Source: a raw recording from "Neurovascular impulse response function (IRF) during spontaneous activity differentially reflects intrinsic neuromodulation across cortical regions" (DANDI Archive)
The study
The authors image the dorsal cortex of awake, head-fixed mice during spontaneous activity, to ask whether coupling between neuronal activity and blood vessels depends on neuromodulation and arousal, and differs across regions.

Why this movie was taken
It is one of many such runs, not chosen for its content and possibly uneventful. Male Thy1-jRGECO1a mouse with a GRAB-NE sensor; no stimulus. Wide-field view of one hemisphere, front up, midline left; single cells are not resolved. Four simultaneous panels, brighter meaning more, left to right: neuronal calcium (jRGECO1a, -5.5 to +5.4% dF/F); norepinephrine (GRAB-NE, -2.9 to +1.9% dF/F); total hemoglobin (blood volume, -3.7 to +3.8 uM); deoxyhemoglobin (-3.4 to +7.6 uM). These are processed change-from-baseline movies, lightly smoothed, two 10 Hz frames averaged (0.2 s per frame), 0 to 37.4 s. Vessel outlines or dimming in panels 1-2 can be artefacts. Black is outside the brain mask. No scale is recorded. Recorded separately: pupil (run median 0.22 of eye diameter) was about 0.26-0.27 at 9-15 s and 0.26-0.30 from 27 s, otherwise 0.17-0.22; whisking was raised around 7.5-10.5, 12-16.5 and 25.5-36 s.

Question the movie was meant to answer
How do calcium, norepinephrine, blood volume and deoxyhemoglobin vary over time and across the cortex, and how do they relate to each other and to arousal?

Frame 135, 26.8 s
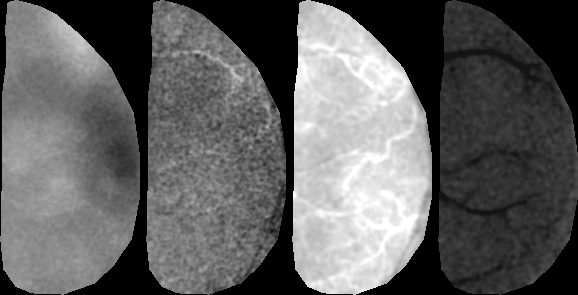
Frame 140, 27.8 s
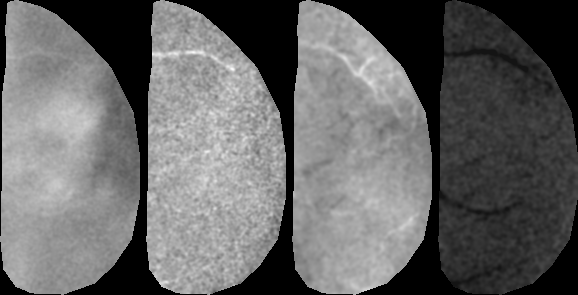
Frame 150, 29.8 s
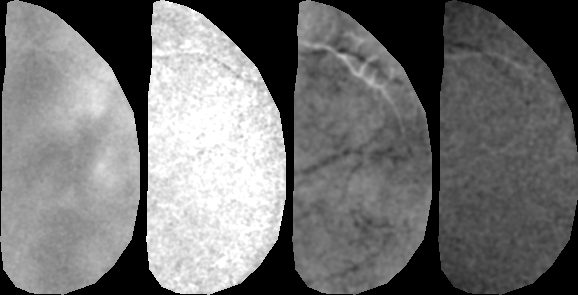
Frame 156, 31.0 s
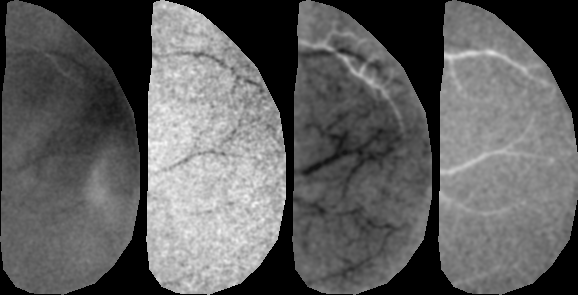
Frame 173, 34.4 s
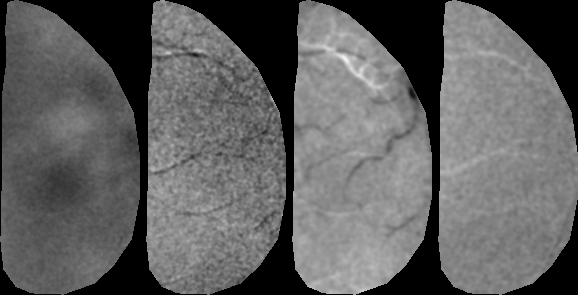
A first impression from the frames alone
A probable pial collateral linking frontal and lateral arterial territories shows up when the lateral territory constricts. Seen: at 29.8-31.0 s a thin bright line extends from the frontal arteriole into cortex where other branches are dark, ending near the lateral trunk; it fades by 32.0 s. At 25.6 s faint bright lines appear to span the same gap and meet the trunk. Known: anterior and middle cerebral artery branches join by pial anastomoses. Inference: this may be such a collateral, filled from the frontal side while the lateral side constricts. If so, the frontal arteriole's smaller swings could be a property of arterial territory rather than of frontal neurons. The notes mention the extension but attribute it to local drive.

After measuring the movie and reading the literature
Thin vessel seems to bridge two arteries
In two recordings of one mouse, a thin vessel on the brain surface runs from a frontal artery up to a side artery, probably as a natural bridge; it stood out in only one of six narrowing episodes, and neither a true join nor blood flow through it was shown.

What is missing comes first. No angiogram, speckle image or red-cell line scan exists here, so neither a true join nor flow direction can be shown. The proposed trigger, constriction of the lateral territory, was tested: the line stood out in 1 of 6 such epochs in two runs of one mouse.

Seen. A thin arc leaves the end of the frontal arteriole and runs back to the lateral trunk. At 29.8-31.8 s it exceeds its flanks by 0.79 uM; 4 of 600 random arcs match it, all lying along the frontal arteriole itself. About four to six seconds earlier, with the trunk dilated, the same path is bright up to a Y with the trunk. In the second run it recurs, displaced with the tissue. It has no deoxyhemoglobin contrast when veins do.

Inferred. A continuous arterial bridge is likely (about 70%), between anterior and middle cerebral branches somewhat less so (55%). One junction angle fits a published anatomical criterion if the lateral limb is upstream.

Against. Contrast is absent or negative in 2 of 11 path bins at frames 117-119 and 161-164, and weak or negative in the last two bins of run 2 frames 78-106. The apparent handover from frontal-like to trunk-like behaviour is not specific to the vessel: paths 5-8 pixels to either side show much the same gradient. The line does not fill; its blood volume falls, only less than its surroundings. Timing gives no direction. Whether frontal vessels swing less because of arterial supply cannot be decided, since frontal calcium and surrounding tissue differ as well.

Processing. These are change-from-baseline maps: a line looks bright when its surroundings fall, which is what happened here. Smoothing of 1.5 pixels could close a small gap at the trunk and blurs vessel into flank. Averaging two frames hides fast propagation. The 37 s excerpts were drawn from the half of the run where pupil size varies most, so event frequency is not representative. Motion is unlikely: veins moved at most 0.05 pixel, and an imposed half-pixel shift was detected. None of these would create a curved line that moves with the tissue between runs.

In print, mouse anastomoses are mapped (PMC6026131), their normal flow is described as low, intermittent and bidirectional (PMC9232412), and reversal after occlusion is measured (PMC7067739). The source's abstract does not mention them; its full text was not found. What remains is one time course of one probable bridge: ordinary anatomy, and a reminder to consider arterial territory in regional coupling maps.

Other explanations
1. Frontal terminal branch that approaches or overlies the trunk without joining, about 20%. For: brightness stops at the trunk at 30-32 s; the 1.5 px smoothing could bridge a gap of a few pixels. Against: bright to the Y at frames 117-129 and in run 2.
2. Dural vessel, about 6%. For: smooth arc crossing another arteriole. Against: appears continuous with the frontal arteriole; literature says pial and dural networks do not connect.
3. Vein, about 3%. Against: no HbR contrast, though a tiny vein could be missed.
4. Motion, noise or scaling, about 1%. Against: null arcs, tested motion control, recurrence.
'Frontal arteriole swings less because of territory, not frontal neurons': cannot tell. In-vessel HbT sd is 1.0-1.2 (frontal, arc) and 1.6-2.1 (trunk) in main, 1.0-1.4 and 2.0-2.8 in run 2, but flanks also rise (about 1.0-1.3 to 1.3-1.5; 1.1-1.5 to 1.6-2.0), frontal calcium sd is lower (1.36 versus about 2.0), calcium weight is lower (0.21 versus 0.36-0.38, but 0.20 lateral to the arc), and NE weight is not smaller frontally (-1.10 versus -0.84). Vessel size differs too.

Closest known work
Nearest, PMC6026131 (opened at passages): maps MCA-ACA/PCA anastomoses and the watershed in 19 mice. Same: the anatomy. Differs: fixed tissue, no dynamics.
PMC9232412 (opened at passages): review; in normal conditions flow in these anastomoses is low, intermittent and bidirectional. Differs: no blood-volume movie of one link.
PMC7067739 (opened at passages): rat ACA-MCA collaterals, flow reversal after occlusion. Differs: ischemia, flow measured.
PMC8980479 (opened at one passage): review of collateral formation.
PMC4922613 (opened at passages): global arousal-linked hemodynamics; vessels weighted differently from nearby pixels.
PMC11177117 (opened at passages): a related imaging system; no collateral passage seen.
PMC7481125 (abstract only): retrograde pial dilation in awake mice.
Left as new: only the hemoglobin time course of one probable bridge in one healthy awake mouse.

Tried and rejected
Filling of the line: rejected, its HbT falls. Lateral constriction as sufficient cause: failed in 5 of 6 epochs. Graded correlation as evidence of a link: dropped, because sideways-shifted paths show it too. Propagation along the link: lags of at most 0.1 s over the clip at 0.2 s per frame, one noisy -0.26 s value in an 8-15 s window, no direction. Territory versus neurons by regression: inconclusive. Motion: rejected with a positive control. Same vessel in other mice: no matched layout.

